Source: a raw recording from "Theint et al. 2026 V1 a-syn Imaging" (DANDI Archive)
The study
Lewy body dementias involve alpha-synuclein aggregates in cortical neurons and impaired visual perception. The authors injected primary visual cortex (V1) of Thy1-jRGECO1a mice with alpha-synuclein pre-formed fibrils, which seed aggregates, or a control solution, then imaged the awake mice through a cranial window over the following months.

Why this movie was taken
It is one of many recordings of spontaneous or visually evoked activity. This one is 3 months after injection; the file does not say which injection. The awake, head-fixed mouse views gratings drifting in one of 8 directions, 1 s each with 3 s of gray between, shown to the opposite eye; onset times and directions are not recorded. Upper layers of V1. Left: jRGECO1a fluorescence, brighter when neurons and their processes fire; it does not report aggregates. Right: same field, rise above each pixel's 30th percentile (dF/F), black 0% to white +66%; faint flickering grain is photon noise. 150 frames, 0 to 59.6 s, about 0.4 s apart, each averaging 4 raw frames; an excerpt of a longer recording. Pixels 1.1 µm. Frames were rigidly aligned; motion in depth remains, bleaching is uncorrected.

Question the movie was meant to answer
Which cells or processes change in brightness while gratings are shown, when, and how strongly?

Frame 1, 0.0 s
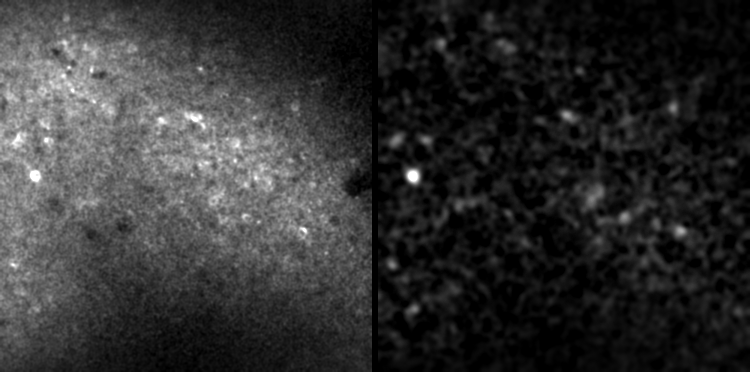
The cells here are excitatory neurons in the upper layers of V1, mostly pyramidal cells under the Thy1 promoter, woven through a dense felt of dendrites and axons. When a neuron spikes, calcium enters through voltage-gated channels and binds jRGECO1a, which brightens within a fraction of a second. In V1 of other Thy1-jRGECO1a mice, under anesthesia, the signal then halves in roughly 110–180 ms [PMC6181368], so a cell that stops firing can look dark one or two frames later, and a signal lasting longer suggests continued spiking. In mouse V1 generally, many neurons prefer particular grating directions, and running or arousal scales their responses. The recording asks which of these neurons fire as gratings come and go, in cortex where seeded alpha-synuclein could have altered excitability or synapses; this mouse's injection is unknown.

At this moment the network is sparsely active. One compact, soma-sized body at the edge of the field far from the dark gap is well above its own baseline, probably a neuron in or just after a burst, while a handful of smaller spots, probably somata or cut dendrites, are modestly raised. The surrounding neuropil glows in raw fluorescence but hardly exceeds baseline, so no broad synchronous volley is under way. Dark gaps are probably blood vessels. A single frame cannot separate a grating response from spontaneous firing.

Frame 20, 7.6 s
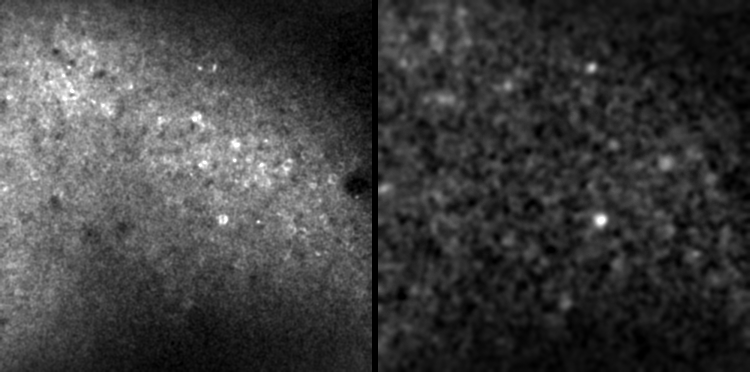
Activity passes from one small set of V1 neurons to another in brief rounds, and by the end the local network as a whole is more active. The neuron that was bursting at the edge far from the dark gap is still bright at 0.4 s, dim by 0.8 s and at baseline by 1.2 s, so its burst was short. The field is nearly silent from 1.2 to 2.0 s. At 3.6 s the same neuron is raised again, close to one 4 s grating interval after its first burst, and at 4.4 s a neuron beside the dark gap fires strongly. After another lull at 4.8 s several separate somata fire from 5.6 to 6.4 s, the strongest below the dark gap. Most have dimmed by 7.6 s, when a different neuron in mid-field is strongly raised, with weaker rises in an upper neuron and one near the dark gap; the mid-field cell's bright ring around a dark centre fits cytoplasmic indicator largely excluded from the nucleus.

The neuropil also rises across the field between 5.2 and 7.6 s, to roughly 10% above baseline, so many dendrites and axons are probably receiving or carrying shared input. A grating response could do this, as could running or arousal; without stimulus times these cannot yet be separated.

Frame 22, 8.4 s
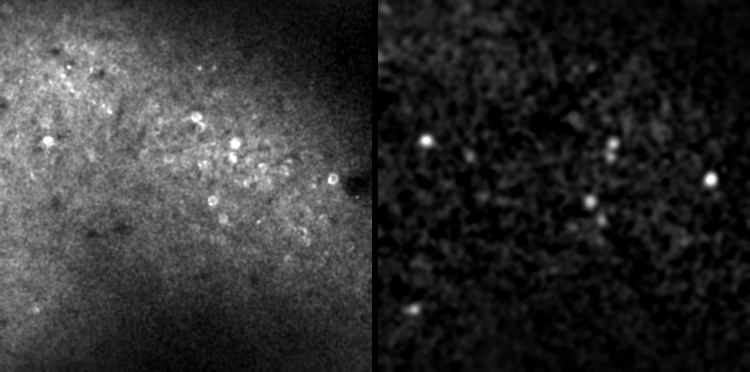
Firing passes to a new, spatially scattered set of V1 neurons while the neuropil quiets. The mid-field neuron that was strong at 7.6 s, with its companions in the upper field and near the dark gap, is still raised at 8.0 s and mostly dimmed by 8.4 s; two frames of strong signal probably mean that it kept firing to about 8.0 s. A neuron beside the dark gap brightens by 8.0 s and stays high. By 8.4 s others join it within one sampling step: one on the far side of the field, an adjacent pair, a ring-shaped soma near the fading cell, and a weaker one far from the rest.

The diffuse neuropil rise recedes over the same 0.8 s, so these are probably individual cells bursting rather than a field-wide volley. Firing thus passes from one set to another within about 0.8 s, as it could if some cells answer a grating while it is shown and others answer later or when it ends. The sets at 6.4 and 8.4 s are about 2 s apart. With gratings starting every 4 s, both are unlikely to be prompt responses to successive gratings; one may be spontaneous, arousal-linked or an offset response.

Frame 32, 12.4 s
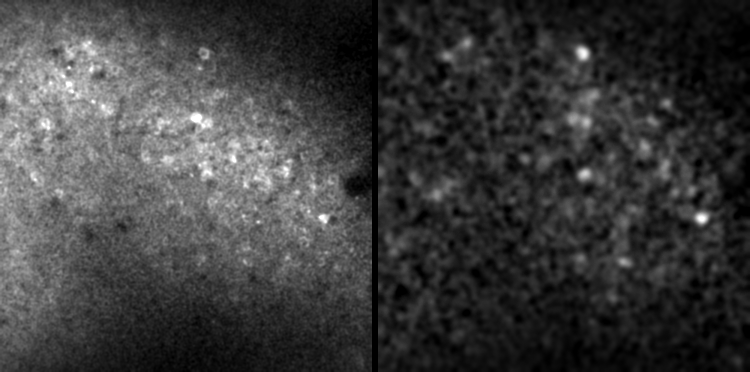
V1 moves through another round of sparse firing, a lull and renewed activity, each time in largely different neurons. The scattered set raised at 8.4 s is mostly dim by 8.8 s and near baseline by 9.2 s, except for one of the adjacent pair that peaks at 8.8 s. This quick, staggered decline fits jRGECO1a following cells that stop firing at slightly different moments. Two other neurons toward the upper edge are then raised, and by 9.6 s more somata join on the side away from the dark gap while the neuropil lifts nearly as much as at 7.6 s. A few somata are still raised at 10.4 s, one of them new. Most are quiet by 11.2 s, and at 11.6 s the neuropil dims too.

By 12.4 s two widely separated neurons are strongly raised: the one below the dark gap that fired at 5.6 s, and one near the upper edge that was only weakly raised then. Weaker somata and neuropil are raised between them, suggesting shared drive. The 4 s since 8.4 s matches the grating interval, and different cells could reflect different directions, but the 9.2–9.6 s activity falls in between, so spontaneous or arousal-linked firing is probably mixed in.

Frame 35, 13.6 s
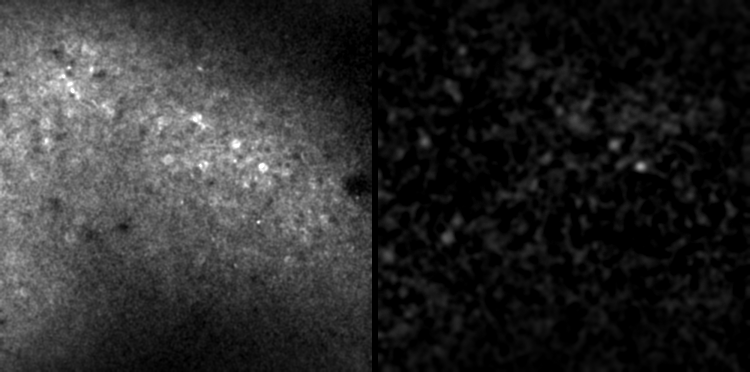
The shared rise in V1 activity ends, with firing passing through two small sets of neurons on the way down. The neuron below the dark gap stays strongly raised through 12.8 s, probably by continued firing, while the upper-edge one is already dimming, and a soma beside the dark gap joins them. By 13.2 s all three are near baseline and two neurons on the opposite side of the field are strongly raised. They are mostly dim by 13.6 s, when two mid-field somata are modestly raised.

The neuropil is still lifted at 12.8 s, falls by 13.2 s and is near baseline by 13.6 s, so the shared drive was probably brief. A 1 s grating could produce this, but so could a short arousal event. The opposite-side pair's collapse within one 0.4 s step is about what jRGECO1a's fast decay allows once firing stops, so each was probably a single short burst. A fine process stands out more clearly at 13.6 s, as expected when the diffuse glow around it falls.

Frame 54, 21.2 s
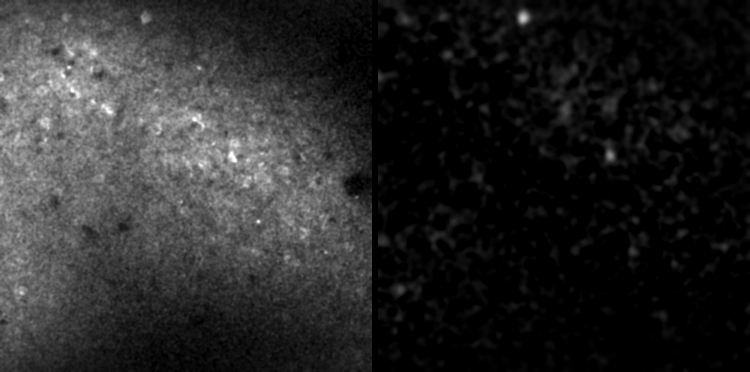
V1 goes from quiet through several short, field-wide rises and back to quiet, while small sets of cells fire in turn. One neuron on the side away from the dark gap bursts at 14.0 s, and the network is quiet by 14.4–14.8 s. The neuropil then lifts briefly three times, around 15.6, 17.6–18.0 and 19.2 s, dipping to a weak level between, and is gone by 20.0 s; at 20.4 s the whole field is clearly below its usual level. These separate pulses, each a second or so long, argue against one sustained state of arousal. Those at 15.6 and 19.2 s are near the grating interval, while the 17.6 s pulse falls between.

The somata show a firmer link to timing. One distant neuron is strongly raised at 16.0 s and again at 19.6–20.0 s. At 16.4 s three widely separated somata that fired together at 8.4 s fire together again, exactly two grating intervals later, and fade by 17.2 s, when a different mid-field neuron is strong. A repeated response to similar gratings is a plausible reason. Neuropil pools many dendrites and axons, including those of cells outside the plane, so it need not follow these few cells.

At 21.2 s an upper-edge neuron is strongly raised and a mid-field one moderately, over mostly quiet neuropil, which fits sparse individual firing.

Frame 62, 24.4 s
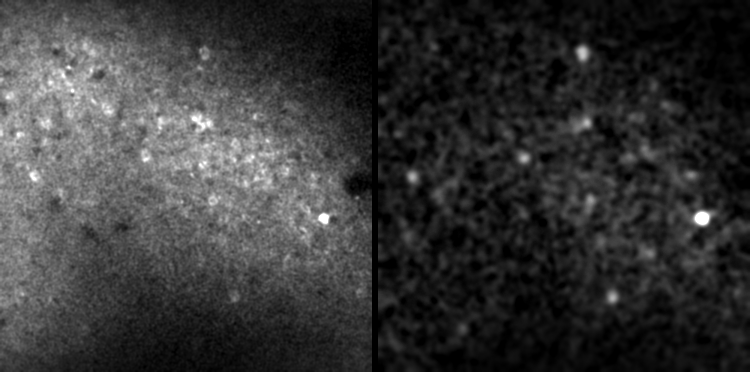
V1 idles through three seconds of sparse, shifting activity, then several scattered neurons rise together within one sampling step. The upper-edge neuron is back near baseline by 21.6 s, and through 24.0 s only a few different somata are raised at a time over largely quiet neuropil, a few of them strongly: one on the side away from the dark gap at 22.0 s, a ring-shaped soma near the upper edge at 22.8 s and one near the field's corner at 23.6 s. By 24.4 s the neuron below the dark gap is far above its baseline, the strongest rise of this interval, and at least four others across the field are raised while the neuropil lifts. Several cells and neuropil rising together suggests shared input.

Two of these cells, the neuron below the dark gap and the ring-shaped upper one, also led the 12.4 s activity, exactly three grating intervals earlier. With the set shared by 8.4 and 16.4 s, this makes recurrent, grating-timed responses by selective cells likely, a cell answering some gratings and not others. The ring-shaped neuron's extra burst at 22.8 s cannot be a prompt response to a successive grating, so the same cell also fires at other times, spontaneously or with arousal.

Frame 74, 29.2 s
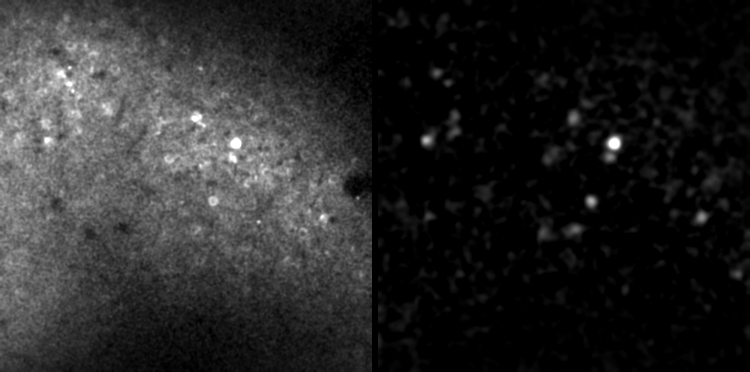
V1's shared rise continues for over a second, and a second strong rise hands over to a sparse, very bright set of cells. The neuron below the dark gap is still raised at 25.2 s, now joined by a mid-field soma and a neuropil lift of about 10%, one of the largest so far, while most other cells from 24.4 s have dimmed. Somatic firing is weakest at 26.8 s, although the neuropil never falls fully to baseline.

At 27.2 s the neuropil jumps again and a cluster of mid-field somata brightens, joined at 27.6 s by one nearer the dark gap. By 28.4 s most of these have dimmed and four other somata are strongly raised; at least two of them, including the soma active at 25.2 s, were modestly raised at 27.6 s. At 29.2 s one of the four is still very bright and the others are fading.

The handover closely repeats the one at 7.6–8.4 s, exactly five grating intervals earlier. The mid-field, upper and near-gap neurons that led at 7.6–8.0 s lead again at 27.6–28.0 s, and at least three of the cells that followed at 8.4 s follow again at 28.4 s. A response to a similar grating, an early set during it and a second set later or at its end, is now the likeliest reading, though direction is unknown.

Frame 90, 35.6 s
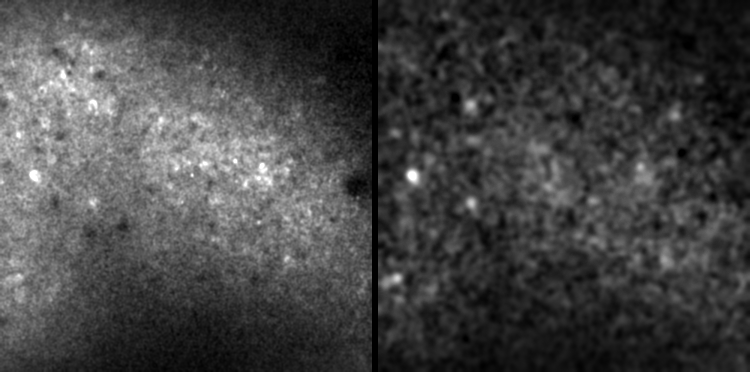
V1 goes through a lull, two rounds of sparse firing and then the largest field-wide neuropil rise so far. The somata bright at 29.2 s are near baseline by 30.0–30.4 s, when one neuron on the side away from the dark gap is raised, and at 31.2 s only weak somatic rises remain over slightly lifted neuropil. The neuron first seen bursting at 0.0 s then fires strongly from 31.6 to 32.4 s, long enough to need continued spiking.

By 32.4 s four other scattered somata are also strongly raised with little neuropil change. Three of these, including the one below the dark gap and the upper ring-shaped cell, also rose at 12.4 and 24.4 s. The one below the dark gap fades by 33.2 s and brightens again at 33.6 s, probably a second burst. At 34.4 s a different set is raised. By 35.6 s most of it has dimmed, and neuropil lifts across the field while the neuron active at 31.6–32.4 s is strongly raised again, 4 s after its previous onset. Fine tissue structure changes slightly and gradually over this interval, so a slow depth drift may contribute, but it is too slow to make these bursts.

The same cells returning at whole multiples of 4 s makes grating-driven firing likely, while the 34.4 s set falls between, so spontaneous activity is probably mixed in.

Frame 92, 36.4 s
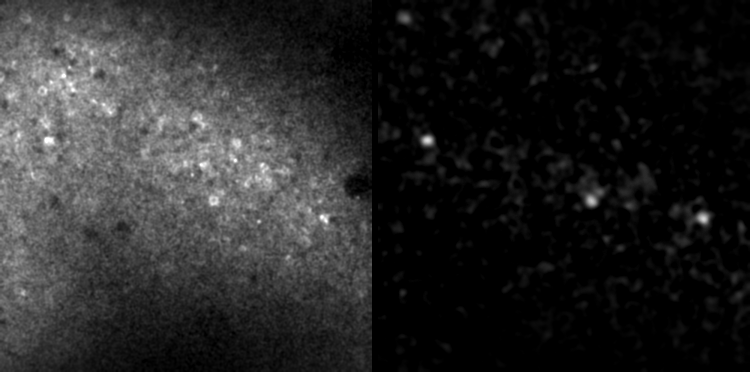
V1's field-wide neuropil rise collapses as firing passes to a few scattered neurons. The far-edge neuron that was bright at 35.6 s fades at 36.0 s and is near baseline by 36.4 s, plausible clearance after a burst. At 36.0 s several somata are modestly raised over weakening neuropil. Two of these, one far from the dark gap and one ring-shaped in mid-field, strengthen by 36.4 s, so their firing probably began before the neuropil went dark. A third neuron, below the dark gap, rises within that last step.

Shared input probably ended while these cells kept firing. The neuropil falls over two steps, fast but within reach of jRGECO1a's decay, and fine processes stand out mainly because the diffuse glow around them is gone.

The two strengthening somata are cells that fired together at 8.4, 16.4 and 28.4 s, all whole multiples of the grating interval from 36.4 s. As at 8.4 and 28.4 s, they follow about 0.8 s behind a neuropil rise. This strengthens the case that they answer particular gratings, perhaps late in the stimulus or at its end.

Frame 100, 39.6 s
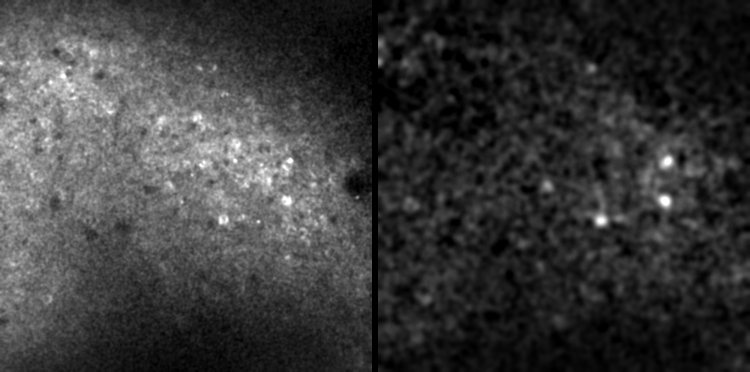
V1 quiets after the last round of firing, then three neurons burst together as the neuropil lifts. By 36.8 s two of the somata strong at 36.4 s are back near baseline, the one below the dark gap is fading, and another mid-field neuron is briefly bright. At 37.2 s a neuron on the side away from the dark gap bursts strongly, the brightest of the lull and out of step with the 4 s series. The field is nearly inactive at 37.6 s. One upper neuron is raised at 38.0 s and fades by 38.4 s, and at 38.8 s the whole field is about 10% below its usual level.

Neuropil begins lifting by 39.2 s, before the three somata rise at 39.6 s, so shared input probably precedes their bursts. One bursting neuron also shows thin processes leaving its soma, probably dendrites in which backpropagating spikes open calcium channels.

Two of the three, in mid-field and near the dark gap, also led at 7.6–8.0 and 27.6–28.0 s, eight and three grating intervals earlier. They fire with the early neuropil rise, whereas the 36.4 s cells followed theirs by about 0.8 s. The 3.2 s between these volleys is therefore not a broken rhythm: both fit one 4 s cycle with an early and a later set of responding cells.

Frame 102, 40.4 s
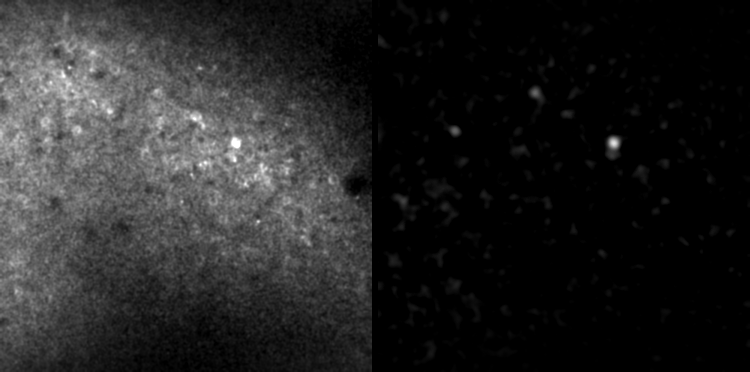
V1's shared activity ends abruptly, and a different mid-field neuron is left as the brightest cell. At 40.0 s the neuropil is already receding. The bursting cell with thin processes has largely dimmed, and the lower of the two somata near the dark gap is only slightly weaker. Its neighbour is still very bright, probably because it fired longer or again.

By 40.4 s both of those cells and nearly all the neuropil lift are gone, while one mid-field soma is strongly raised and two on the side away from the dark gap are weakly raised. A fall from near peak to baseline within 0.4 s fits the fast decay of jRGECO1a if firing stopped soon after the previous frame. Fine tissue structure does not change measurably at this step, so a depth shift is an unlikely cause and the newly bright soma is probably bursting.

That soma also followed the same near-gap neuron at 28.4 s and, more weakly, at 8.4 s. The handover thus recurs at multiples of the grating interval, consistent with an early and a later phase of response to each preferred grating.

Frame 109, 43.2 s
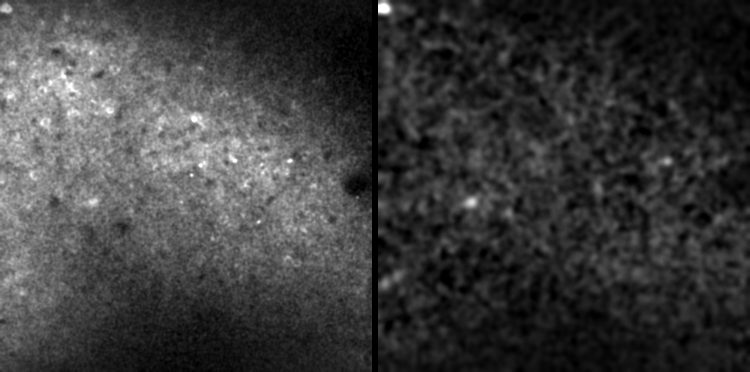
V1 shifts from near-silence to a field-wide rise in neuropil activity, while only a few somata fire at any one time. The mid-field neuron left bright at 40.4 s is still strong at 40.8 s, fades at 41.2 s and is near baseline by 41.6 s. Because jRGECO1a in such mice halves in under 0.2 s, a signal this prolonged means that the cell probably went on spiking for about a second.

The neuropil lifts weakly and unevenly from 41.2 s, mainly below the dark gap at first, and doubles in the last step to cover most of the field at 43.2 s. Somata do not follow in step: a ring-shaped neuron on the side away from the gap peaks at 41.2 s, then scattered cells rise modestly. Another on that side builds from 42.4 to 43.2 s, when a cell cut by the field's corner is also very bright.

The weak early lift could be spontaneous or arousal-linked, whereas the 43.2 s jump comes 3.6–4 s after the 39.2–39.6 s rise and fits the next grating. The near-gap neuron of the early set is also modestly raised then.

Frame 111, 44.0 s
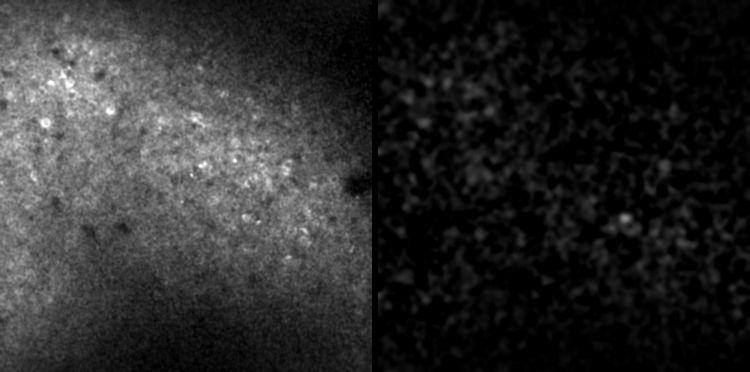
V1's shared rise ends in near-silence, with the neuropil outlasting the cell bursts that accompanied it. By 43.6 s the strong opposite-side soma is near baseline and the corner cell is mostly dim, while neuropil is still lifted and a different set of somata is modestly raised, including one below and inward of the dark gap. By 44.0 s the neuropil lift is largely gone and that soma is the clearest remaining signal, only slightly weaker, so it probably kept firing.

The opposite-side soma had built up gradually, yet its loss in one 0.4 s step needs no more than an end to firing, given how quickly jRGECO1a decays. Fine tissue structure is stable across the step, so a depth shift is not needed to explain it.

Neuropil has now collapsed by about 36.4, 40.4 and 44.0 s. This near-4 s spacing matches the grating cycle and fits brief visual drive that ends with each grating, though arousal or movement triggered by the stimulus could share that timing.

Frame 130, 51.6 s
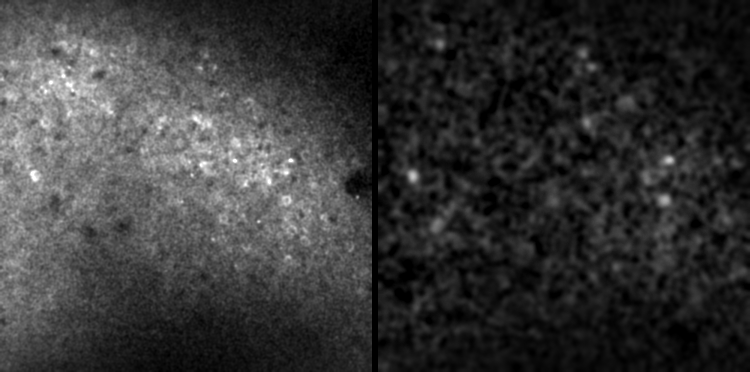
V1 swings between near-silence and two field-wide neuropil rises, each with scattered somata firing. The field falls well below its usual level at 44.8 s, is weakly active at 45.2–45.6 s with a few mid-field and near-gap somata, and is almost silent at 46.4 s. At 47.6 s a soma below the dark gap bursts strongly with the far-edge neuron first seen at 0.0 s, as neuropil lifts. At 48.4 s the neuropil has dropped and two other cells are bright, one far from the gap and one in mid-field: the same pair that fired together at 8.4, 16.4, 28.4 and 36.4 s. Early cells thus again give way to a second set within 0.8 s.

Between the rises different cells fire alone: one mid-field soma is strong at 49.6 s, others follow at 50.0–50.4 s, and the field is nearly silent at 50.8 s. By 51.6 s neuropil lifts again, with the far-edge neuron and two near the dark gap strongest. The far-edge cell and one of the near-gap pair were also raised around 48.0 s.

Neuropil has now been high at 35.6, 39.6, 43.2–43.6, 48.0 and 51.6 s. With the same cells returning at the same point in the 4 s cycle, gratings are the likeliest pacemaker, while the 45.2 and 49.6–50.4 s firing is probably spontaneous.

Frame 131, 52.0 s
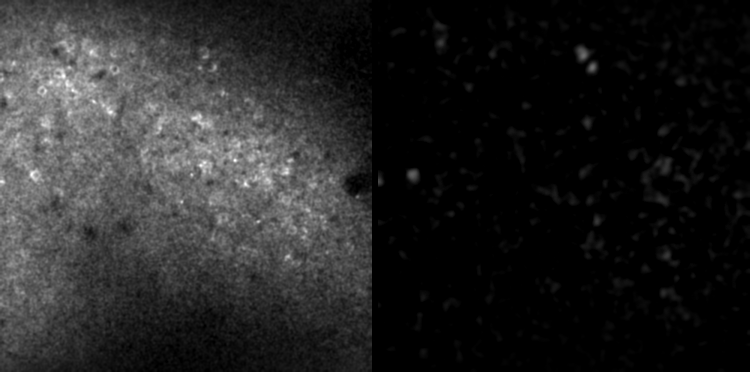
V1's field-wide rise ends within one sampling step, as it has after earlier rises in the 4 s series. The neuropil lift is gone by 52.0 s and both bright somata near the dark gap dim in the same 0.4 s, a speed that jRGECO1a can follow if shared drive stops and the cells fall silent. The far-edge neuron only dims, so its firing probably ended slightly later.

Two neighbouring upper neurons, weakly raised at 51.6 s, are now the clearest signal. One of them was in the early set at 7.6–8.0 and 27.6–28.0 s and the other fired at 12.4, 24.4 and 32.4 s, so both are cells with a history of firing at these points in the cycle.

Fine tissue structure does change slightly at this step, so a small depth shift may exaggerate the drop in some cells. It cannot account for the rhythm as a whole, because similar collapses at 40.4 and 44.0 s came without a measurable structural change.

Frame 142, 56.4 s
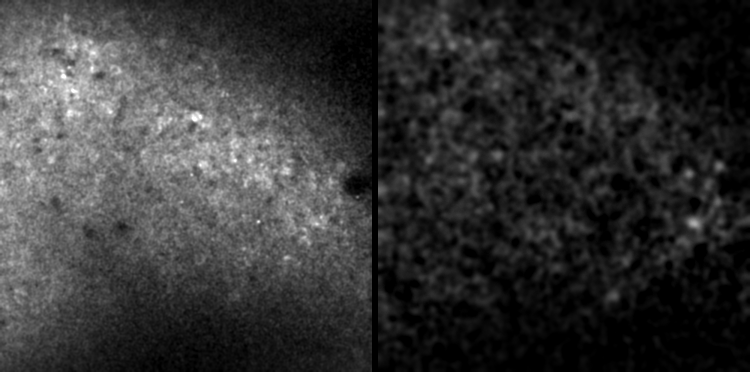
V1 passes from near-silence through scattered firing to another field-wide neuropil rise. At 52.4 s the whole field is about 10% below its usual level, with one weak mid-field soma. By 52.8 s the field is still almost inactive, then at 53.2 s one neuron on the side away from the dark gap bursts strongly. Neuropil lifts modestly by 53.6 s with a few somata, and by 54.4 s a largely different, scattered set is raised. At 54.8 s a ring-shaped neuron beside the dark gap becomes by far the strongest signal as neuropil recedes; it fades at 55.2 s and is near baseline by 55.6 s. These bursts fall in the middle of the 4 s cycle, so they are probably spontaneous, arousal-linked or tied to the gray interval.

At 56.0 s the near-gap neuron of the early set, the mid-field cell of the second set and a neuron near the corner rise together, 4 s after 52.0 s. By 56.4 s neuropil covers most of the field, but only one soma below the dark gap and a few weaker ones stand out, so pooled input is broader than local bursting.

The neuropil peak comes 4.8 s after 51.6 s, while the early-set neuron is on time. Single responsive cells therefore keep the grating rhythm better than the neuropil, which probably mixes visual input with changing arousal.

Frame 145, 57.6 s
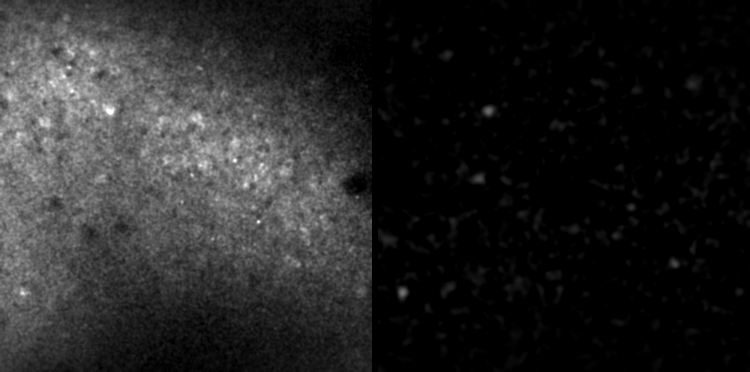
V1's field-wide rise ends over about 0.8 s, while a few neurons on the side away from the dark gap become active. At 56.8 s neuropil is still lifted and several mid-field somata are modestly raised alongside the neuron below the dark gap. By 57.2 s that neuron is near baseline and most of the lift is gone, with a weak remnant mainly on the opposite side. By 57.6 s neuropil is nearly silent.

A soma near the opposite edge appears at 57.2 s and strengthens by 57.6 s, when another opposite-side neuron is also raised, so both probably fired as shared input faded. Ring-shaped somata stand out more as the diffuse signal falls, and fine tissue structure is unchanged, so a depth shift is not needed to explain the loss.

The edge neuron also brightened in the middle of earlier cycles, around 22.0, 30.4–31.2 and 54.0–54.8 s, and tends to dip when other cells respond. It is probably held down while the grating is shown and recovers in the gray period, or responds after it. This collapse comes 5.2 s after the one at 52.0 s, off the earlier near-4 s spacing, so arousal or other internal input probably helps set the neuropil level.

